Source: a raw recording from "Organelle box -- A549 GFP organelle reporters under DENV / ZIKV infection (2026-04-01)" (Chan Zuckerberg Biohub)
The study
Live A549 human lung adenocarcinoma cells, each well carrying one GFP-tagged organelle marker (SEC61B, TOMM20, EEA1 or CLTA), were imaged in 3D on a spinning-disk confocal every 6 h, either uninfected or after dengue or Zika virus was added, with two replicate wells each.

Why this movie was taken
It is one of 17 Zika-condition fields with the CLTA marker (wells D5, D6), made for comparison with uninfected and dengue fields; it was not chosen for what it shows. This field is from well D6. Left: GFP-CLTA, a marker for clathrin-coated vesicles, as a maximum projection that may not span the whole cell depth, gamma 0.7, fixed contrast; the brightest parts can saturate. Right: label-free phase, one plane. Four frames, 0, 6, 12 and 18 h after the first; filming began an unspecified few hours after virus addition, and no dose is given. Scale 0.352 µm per pixel. No channel reports which cells are infected. Bleaching, drift and focus are uncorrected, and cells can move, divide or detach unseen between frames. Fields of one well may overlap and are not independent replicates.

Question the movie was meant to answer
In a well given Zika virus, do CLTA distribution, cell shape or cell number change over 18 h, and does any change differ from uninfected wells?

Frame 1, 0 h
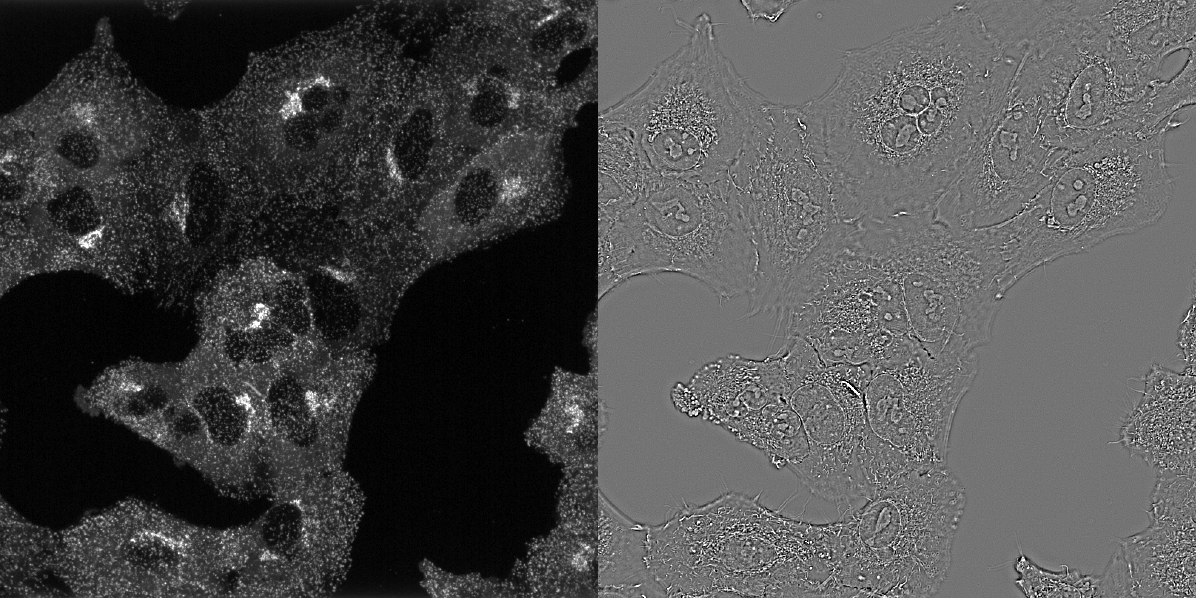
These A549 lung epithelial cells are running ordinary clathrin traffic. Clathrin light chain A sits on the heavy-chain triskelia that assemble into coats, so GFP-CLTA reports coats at several sites. The fine puncta across each cell are probably coated pits and vesicles at the plasma membrane, plus some on endosomes. The bright patch beside most nuclei fits the trans-Golgi network and nearby endosomes, where clathrin sorts cargo such as lysosomal enzymes. The haze between them is probably unassembled clathrin. Nuclei exclude the marker; puncta over them lie above or below, merged by the projection.

In other work, Zika enters largely by clathrin-mediated endocytosis, replicates on remodelled ER and matures through the Golgi. Filming began hours after virus addition, so initial entry has probably passed; the test is whether later infection alters coats, Golgi organisation or survival.

For now the cells look healthy: mostly flat, spread and in contact in sheets with open gaps, with nucleoli clear in phase and compact juxtanuclear clathrin. One cell near the top centre holds several clustered nuclei or lobes, common enough in this cancer line. A cell at the sheet's free tip bears small blebs poor in puncta, perhaps local cortical detachment or early stress. Neither feature identifies infection.

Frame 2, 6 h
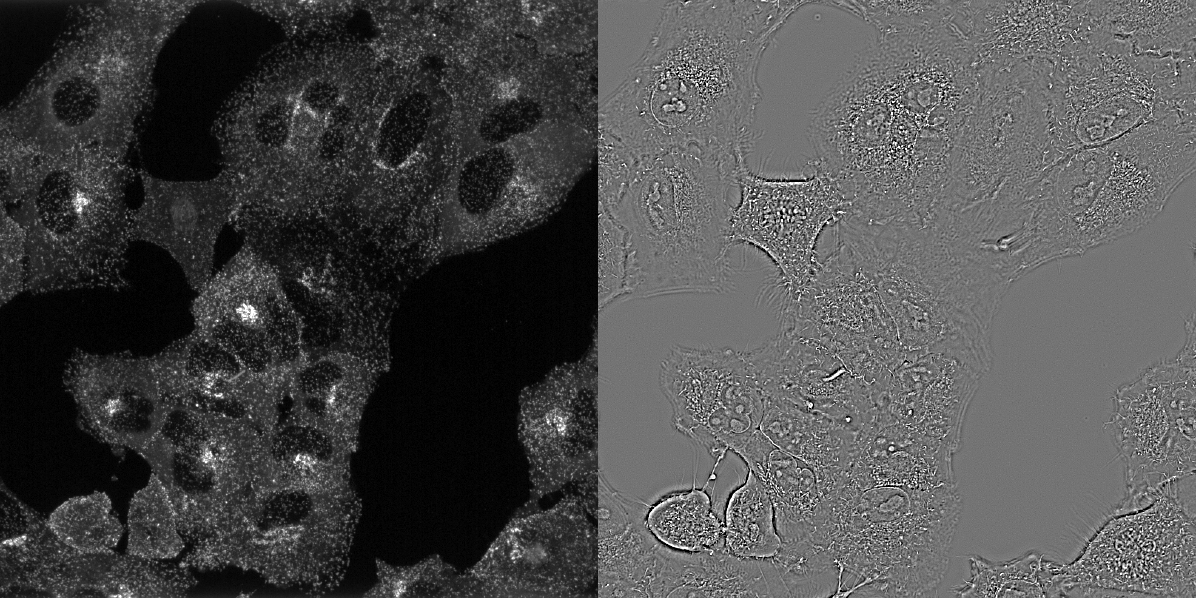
One cell on the upper left is probably in mitosis. The flat cell that lay there at 0 h seems to have retracted: its edges are concave, gaps have opened beside it, and it hangs on by a few attachments, as dividing cells often do. Its juxtanuclear CLTA patch has gone, as expected when the Golgi disperses, and phase shows no nuclear outline or nucleoli but a central group of rod-like bodies, perhaps chromosomes. A smooth CLTA oval, about 9 by 12 µm, sits at its centre. Clathrin also binds the spindle, where in other work it stabilises kinetochore fibres (PMC3702553). Injury is the weaker alternative.

Two compact, touching cells at the lower left, without obvious clathrin patches, are probably new daughters; the division itself was missed. A cell at the lower right may also be mitotic: a small smooth CLTA spot lies at its centre with no nuclear shadow, though it still has a patch.

The central sheet has spread toward the lower gap, and cells now cover about 70% of the field, from 65%. The tip cell's blebs have largely gone, which argues against lasting stress there. Most cells keep their patches. In the multinucleated cell the four nuclei, clustered at 0 h, now sit apart around a round central zone, and the clathrin patch is drawn out, dimmer, along its edges. Something probably occupies that zone, but Golgi rearrangement alone could do this.

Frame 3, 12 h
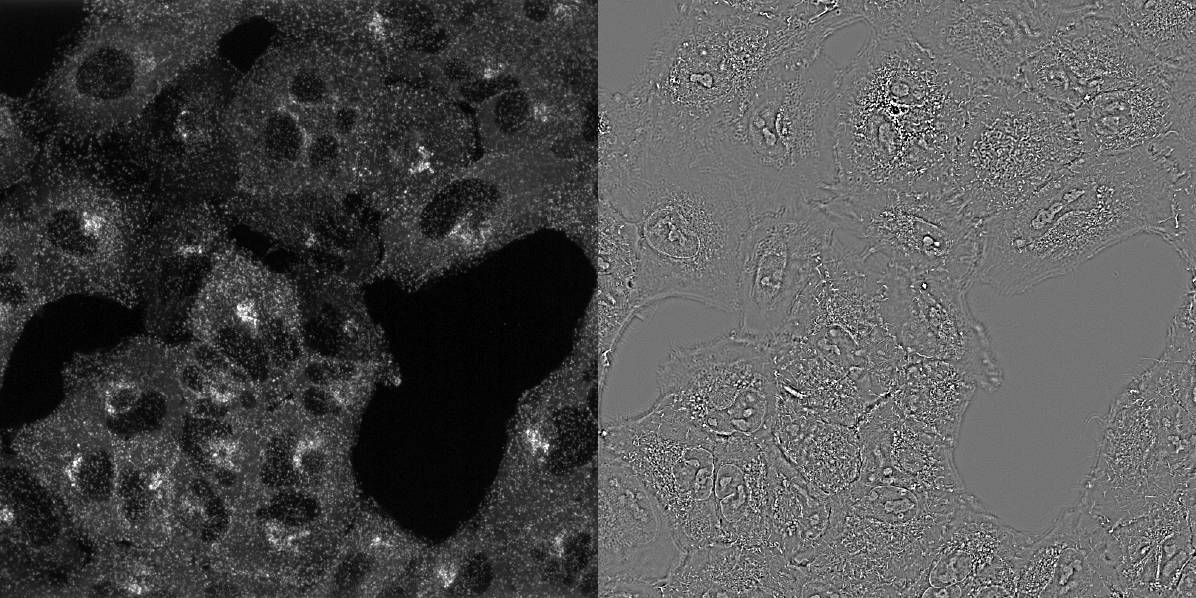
Several cells in the central and lower sheet now hold a rounded body beside the nucleus, rimmed by clathrin. The clearest is in a cell at the left of the sheet: a body about 8 to 9 µm across, poor in CLTA and evenly grained in phase, presses into a bean-shaped nucleus, while the CLTA patch curls around it. A second cell, lower in the sheet, has its patch bent round a similar body. In another human cell line, Zika gathers the ER into a compact, often ring-shaped factory that dents the nucleus, with the Golgi's microtubule-organising centre close by (PMC8699624). That fits a trans-Golgi network pushed to the rim, but no viral or ER marker is present, and an unusual Golgi or centrosomal zone could look alike.

Two flat, puncta-poor cells, one above the other, lie where the retracted cell was at 6 h, each with a nucleus and a small juxtanuclear CLTA patch. They are probably its daughters, although migration from nearby is possible. The compact pair at the lower left has apparently respread into a flat pair with bright patches, consistent with Golgi and trans-Golgi clathrin reassembling after division.

Division, spreading and migration together are closing the gaps; cells cover about 83% of the field. The multinucleated cell persists, its nuclei still apart and its clathrin loose between them. There is no obvious cell loss or widespread coat disruption.

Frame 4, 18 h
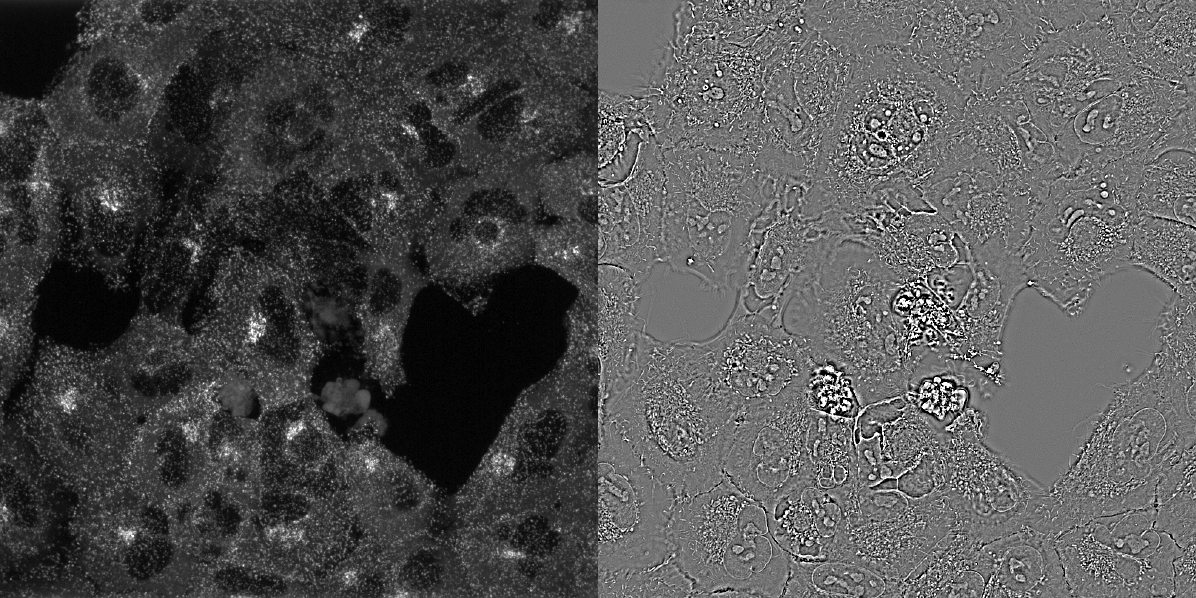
Several cells have probably died in the central sheet, the first clear loss in this field. Two rounded, lobed bodies and a more ragged remnant now lie where flat cells were in contact at 12 h. Their GFP-CLTA is smooth, with no puncta or juxtanuclear patch, so clathrin has probably come off its coats, though bodies standing above the sheet may be partly outside the projection. The lobes suggest apoptosis, in which actomyosin contraction drives blebbing. The lobed bodies still hold GFP, which argues against complete lysis; the ragged remnant is fainter and may have leaked. A bare space around one body supports death in place, although debris could have drifted in.

The rounded bodies beside nuclei persist in the two cells that had them at 12 h. A third cell, above the open gap, now shows the form best: a CLTA ring about 10 µm across, set in the hollow of a strongly bent nucleus that was only slightly dented at 12 h. This progression fits a maturing Zika factory, still unproven here.

The multinucleated cell has lost its clear clathrin patch. Bright round bodies now stand out inside its nuclei, probably nucleoli that have rounded up, perhaps from nucleolar stress; the one dark droplet between the nuclei was already there at 12 h. Most neighbours keep patches and puncta, and cells cover about 89% of the field. Clustered death would fit Zika infection, but crowding or chance remains possible.

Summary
Clathrin coats form and come apart continuously in these A549 cells. GFP-CLTA marks them as puncta, probably mostly plasma membrane pits and vesicles, and as juxtanuclear patches that fit the trans-Golgi network and nearby endosomes. At 0 h flat cells in open sheets show both pools. At 6 h a retracted cell has no patch or nucleus but a smooth central CLTA oval, probably a spindle, and a compact pair lacks clear patches; by 12 h flat cells with patches lie at both places. Two divisions are the likeliest reading, though neither was seen through. From 12 h a few cells carry a rounded, CLTA-poor body, 8 to 10 µm across, rimmed by clathrin and pressed into a bent nucleus, as Zika replication factories do in other cells. At 18 h two lobed bodies and a ragged remnant with smooth, puncta-free CLTA lie in the central sheet, probably dead cells, perhaps apoptotic. In the multinucleated cell the nuclei part around a round zone from 6 h, the patch fades, and at 18 h the nucleoli look rounded. Most other cells keep puncta and patches.

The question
Partly. CLTA distribution changes in single cells: around probable divisions, around the rounded bodies from 12 h, and in the dead cells at 18 h. The field as a whole behaves like the three uninfected fields examined, from two wells. Puncta density falls from 13.3 to 12.6 per 100 µm², and in those controls from 13.3–13.8 to 12.8–12.9. The brightest signal falls about 19%, against 22 to 24%, so the dimming is probably bleaching or growth rather than infection. Cells fill the gaps equally, from 65 to 89% of the field here and from 59–63 to 88–91% there. What differs is local: no dead bodies of this kind were seen in those uninfected fields at 18 h, while similar ones lay in one field of the other Zika well and none were seen in a second field of this well. Controls also have curved nuclei, mostly beside compact bright patches. Net cell number was not counted. With so few fields and infected cells unmarked, a Zika effect on death or clathrin layout is suggested, not shown.

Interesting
1. CLTA-rimmed bodies bend nuclei in at least three cells, two from 12 h and one clearest at 18 h. In a human astrocytoma line, Zika packs the ER into a mostly ring-shaped factory beside a bean-shaped nucleus, in 23% of infected cells at 12 h and 79% at 24 h after infection (PMC8699624). A Golgi or centrosomal zone is the alternative. Low to moderate confidence, since the comparison with controls was by eye and not blind. Test with SEC61B, Golgi, viral envelope and dsRNA stains in 3D, with blind scoring against uninfected wells.

2. The multinucleated cell loses its patch while its nuclei part around a round zone and its nucleoli round up. The same process on a larger scale, or stress in a polyploid cell, could explain it. Moderate confidence in the changes, low in the cause. Test with nucleolar, ER and viral stains, and faster imaging.

3. The probable deaths cluster in the central sheet. In other work A549 cells are largely protected from Zika-induced apoptosis by RIG-I sensing at low virus dose (PMC7349056), so death this early would be notable if viral; crowding or chance is possible. Moderate confidence in death, low in cause. Test with caspase and viral reporters, mapping deaths against infection and density in all wells.

